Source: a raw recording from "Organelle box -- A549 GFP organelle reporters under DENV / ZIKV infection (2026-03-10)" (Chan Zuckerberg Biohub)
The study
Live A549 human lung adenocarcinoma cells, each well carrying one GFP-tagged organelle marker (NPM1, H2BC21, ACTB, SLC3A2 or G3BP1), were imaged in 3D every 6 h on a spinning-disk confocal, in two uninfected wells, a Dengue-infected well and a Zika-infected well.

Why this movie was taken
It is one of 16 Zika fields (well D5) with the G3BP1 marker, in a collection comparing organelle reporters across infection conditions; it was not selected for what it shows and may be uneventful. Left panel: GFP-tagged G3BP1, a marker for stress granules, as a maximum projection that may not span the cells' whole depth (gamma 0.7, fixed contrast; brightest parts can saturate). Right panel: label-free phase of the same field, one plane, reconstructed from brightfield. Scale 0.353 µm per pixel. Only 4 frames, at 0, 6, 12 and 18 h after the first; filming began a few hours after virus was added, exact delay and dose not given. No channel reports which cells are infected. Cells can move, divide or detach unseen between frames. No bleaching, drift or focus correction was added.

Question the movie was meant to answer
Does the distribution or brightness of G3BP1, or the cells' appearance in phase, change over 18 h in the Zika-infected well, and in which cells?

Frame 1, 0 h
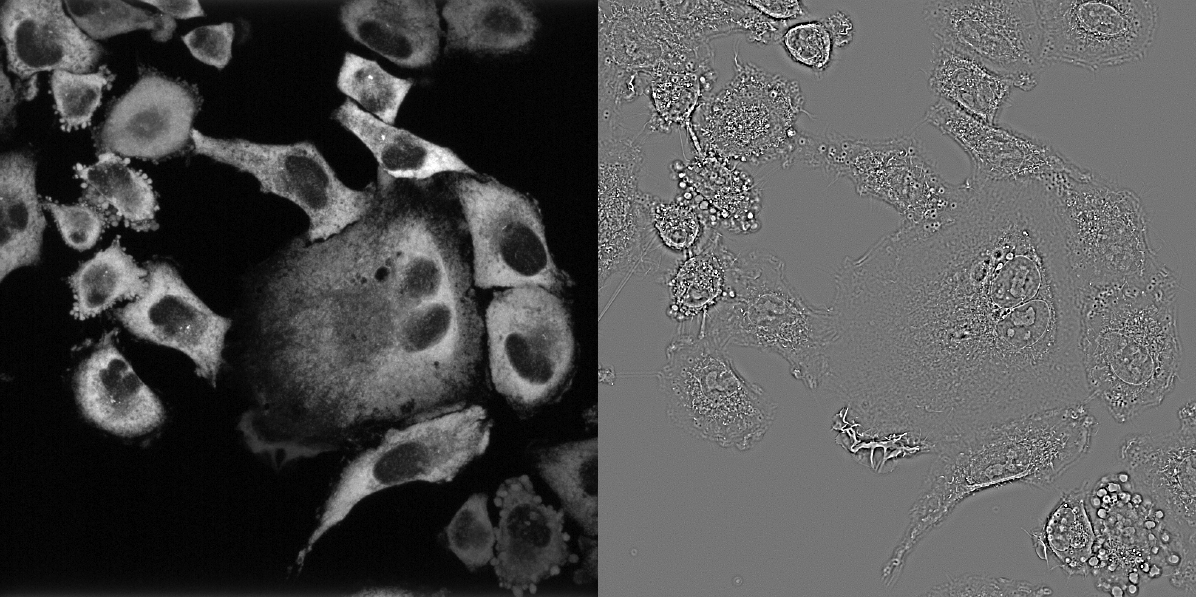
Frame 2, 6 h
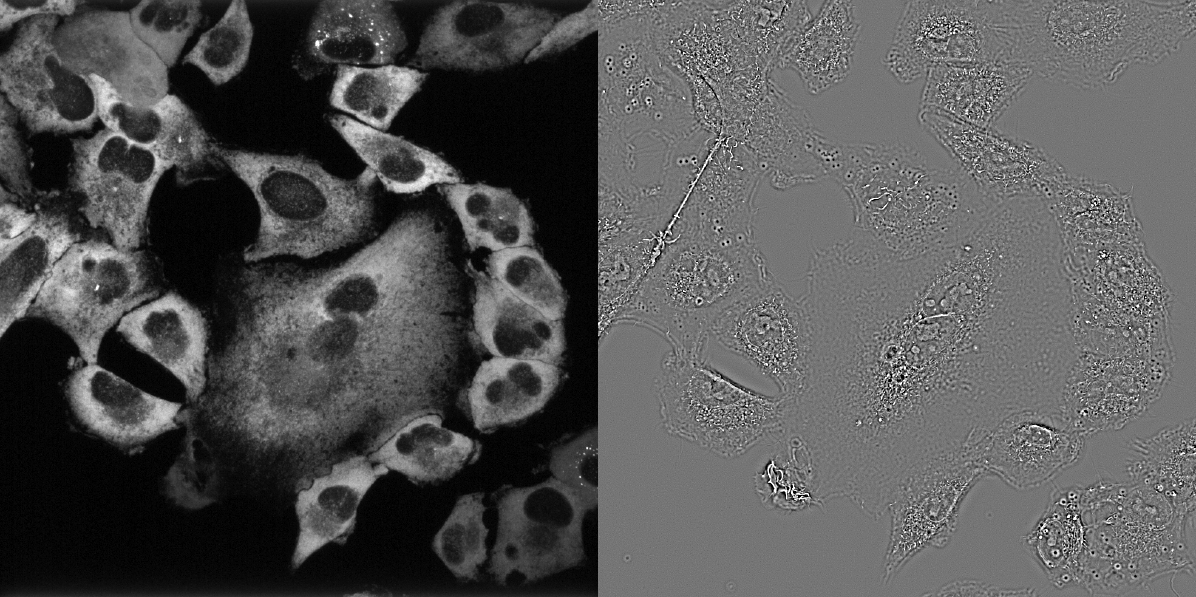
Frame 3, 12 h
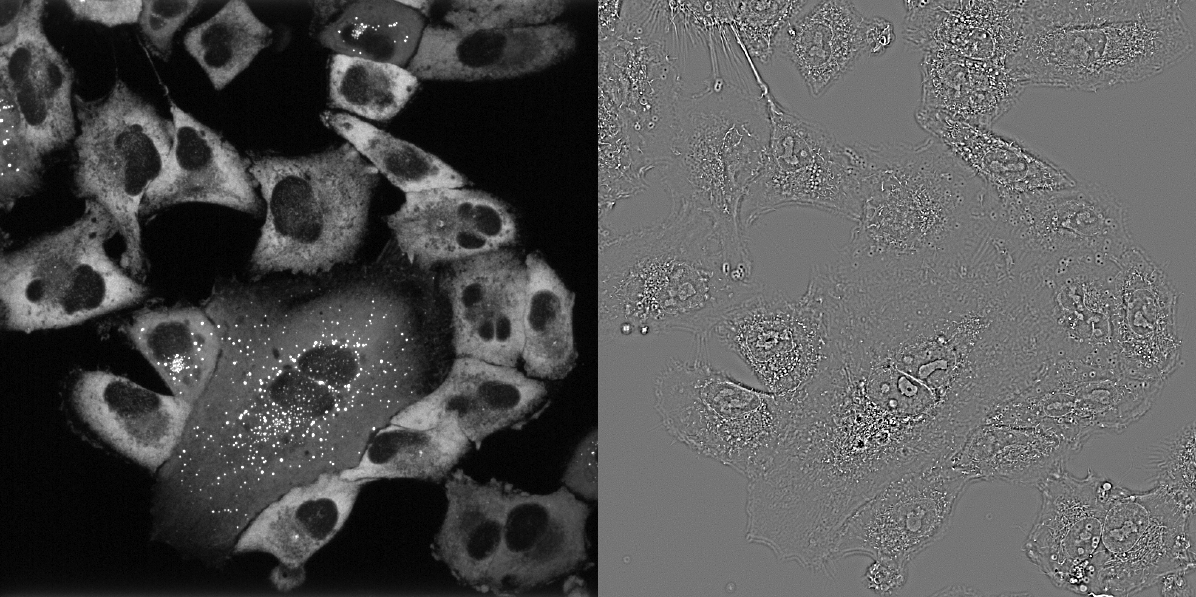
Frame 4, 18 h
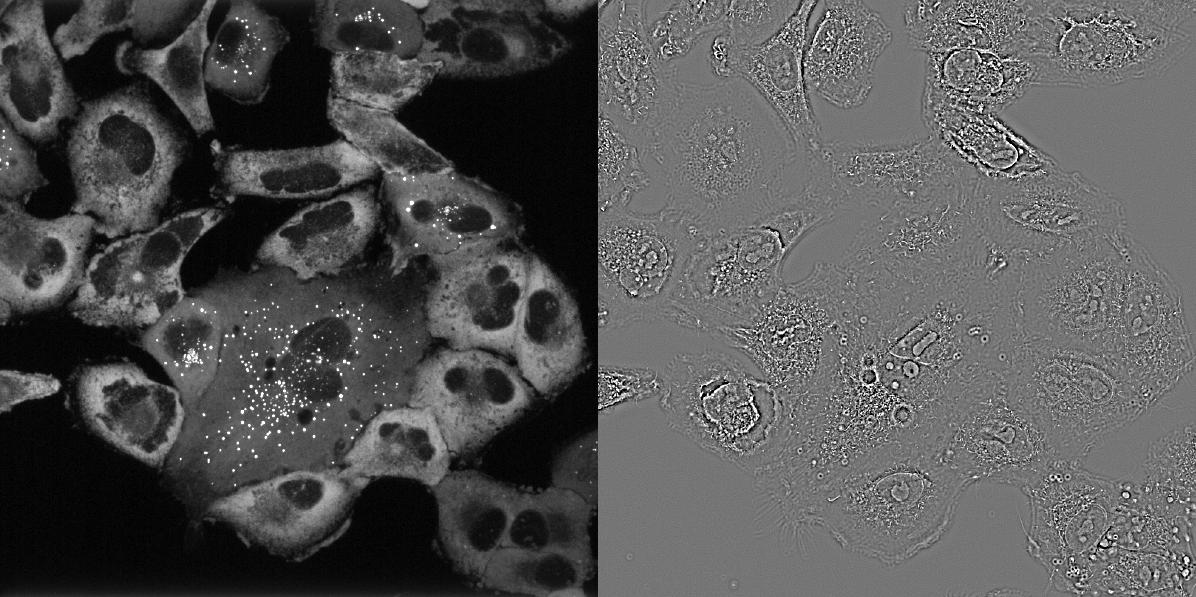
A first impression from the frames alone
Puncta and ragged perinuclear exclusion zones fall in different cells. Seen: at 18 h cells full of puncta keep fairly smooth nuclear borders and lack large ragged zones, while cells with broad ragged zones have no scattered puncta, though they are direct neighbours. Inference: infected cells may split into two outcomes, condensation or extensive membrane remodelling with condensation blocked. That would fit reports that Zika suppresses stress granules in most cells. The puncta cells could also be abortively infected or uninfected bystanders. The number of cells is small.

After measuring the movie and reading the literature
Granules and big cavities in different infected-well cells
In a Zika-exposed well, 29 of 107 lung cells scored by eye were full of bright G3BP1 granules and 11 had large dark cavities around the nucleus, with no clear case of both, but the numbers and a failed automatic check mean this does not show that one prevents the other.

The claim that granules and cavities exclude each other is not established. It needs blind scoring, an infection marker and a spot count that works inside ragged cells. None is available, and the spot count that I ran came out against it: 8 of 11 cavity cells exceed the threshold of 4 spots, and 7 of 11 exceed 5 in an earlier version, against 4 of 67 unclassed cells. Those spots look like strands of cytoplasm, but that is judgement.

What is seen. At 18 h in the main field, by eye, 7 of 27 cells hold many round bright G3BP1 spots, 3 have broad scalloped zones empty of G3BP1, and none has clearly both. In the clear cases phase shows a separate border around the zone. Three more fields of the same well show both forms. Together, 29 puncta cells and 11 cavity cells among 107 give no double, with 3.0 expected (p = 0.025). Three ambiguous cells were left out; one counted as double gives p = 0.10, all three 0.37. In the main field alone chance gives zero overlap 39% of the time. Neither form was scored in 23 cells of one uninfected field; one Dengue field had puncta or aggregates in 6 of 22 cells and no scored cavity.

Could the picture make it? The maximum projection may not span the cell. A spot in any plane shows, but cytosol above or below hides a cavity, and spots in unsampled planes of a tall cavity cell are lost. Either could create apparent separation, and this cannot be excluded. 

What it may mean. Granules in a minority of cells and patchy stress signalling are known: the nearest paper, PMC13288479, finds p-eIF2-alpha in 30-40% of infected A549 cells. The spots could be stress granules or RNase L bodies (PMC7008361). The cavities resemble the ER-derived vacuoles reviewed in PMC6971992. All of these identities are untested here, as is infection of any cell and any block of condensation. 

By eye, puncta often precede cavities, some at 6 h and more by 12 h, while most clear cavities are seen at 18 h; roughly 6 of 11 cavity cells could be matched by position to 12 h and had no scattered puncta. This is against a simple puncta-then-cavity sequence but six-hour gaps leave it open. 

What is left as new is only a lead: the two forms compared in the same live cells, which I did not find in print. Blind scoring of all 16 Zika fields, then dsRNA, ER and p-eIF2-alpha staining, would decide it.

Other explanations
1. Genuine alternative outcomes (one form excludes the other). For: 0 seen v 3.0 expected; no scattered puncta at 12 h in the roughly 6 of 11 cavity cells that I could match by position. Against: p = 0.10 as soon as one ambiguous cell is a double; 8 of 11 cavity cells exceed the spot threshold. About 0.12.
2. Stages in one cell. Against: no puncta cell was seen to become a clear cavity cell. For: one place in ZIKV_14 with puncta at 6 and 12 h holds a disrupted ambiguous cell at 18 h, identity uncertain; 6-h gaps. About 0.1.
3. Puncta cells are uninfected bystanders. Against: 0 of 23 in the uninfected field; but signals from infected neighbours could act, and there is no marker. About 0.08.
4. Cavities are general swelling or death, or projection effects. Against: phase border; 0 of 23 uninfected. For: some affected cells look disrupted. About 0.05.
The claim that condensation is blocked in cavity cells needs a stress challenge and cannot be tested here.

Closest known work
Nearest: PMC13288479 (opened at passages). p-eIF2-alpha in 30-40% of WNV- or Zika-infected A549 cells by 24 h; G3BP1 granules in about 30% of WNV-infected (not Zika) A549 cells; GADD34-expressing WNV cells have lower p-eIF2-alpha and more dsRNA; replication vesicles cluster beside the nucleus. Same: same cell line, cell-to-cell variation. Differs: fixed cells, no cavities scored against granules.
PMC6613768 (opened at passages): granules in 1-25% of Zika-infected Huh7 cells depending on marker, about 10% for TIA-1; arsenite granules suppressed. Differs: Huh7, fixed, no cavities.
PMC6971992 (review, opened at passages): cites Monel 2017 for ER-derived vacuoles and paraptosis-like death in Zika-infected cells. Monel 2017 not read.
PMC7008361 (opened at passages): small round RNase L-dependent G3BP1 bodies in A549 cells after dsRNA.
PMC8177694 (opened at passages): RNase L activation varies between Dengue-infected A549 cells.
PMC10754076 (abstract only): ER concentrated in perinuclear flavivirus compartments.
Left as new: only the unproven per-cell relation of the two forms in live cells.

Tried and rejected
Automatic spot counts as class label, three versions: none separated cavity from puncta cells; this counts against the exclusion claim as well as against the method. Solidity of the dark area: not discriminating. Dimmer or smoother cytoplasm in puncta cells: not supported. Ellipse outlines cut some cells, notably other4 cells 5 and 20, so their values are unreliable. Timing of puncta and cavities was judged by eye, not counted. Two papers could not be opened.

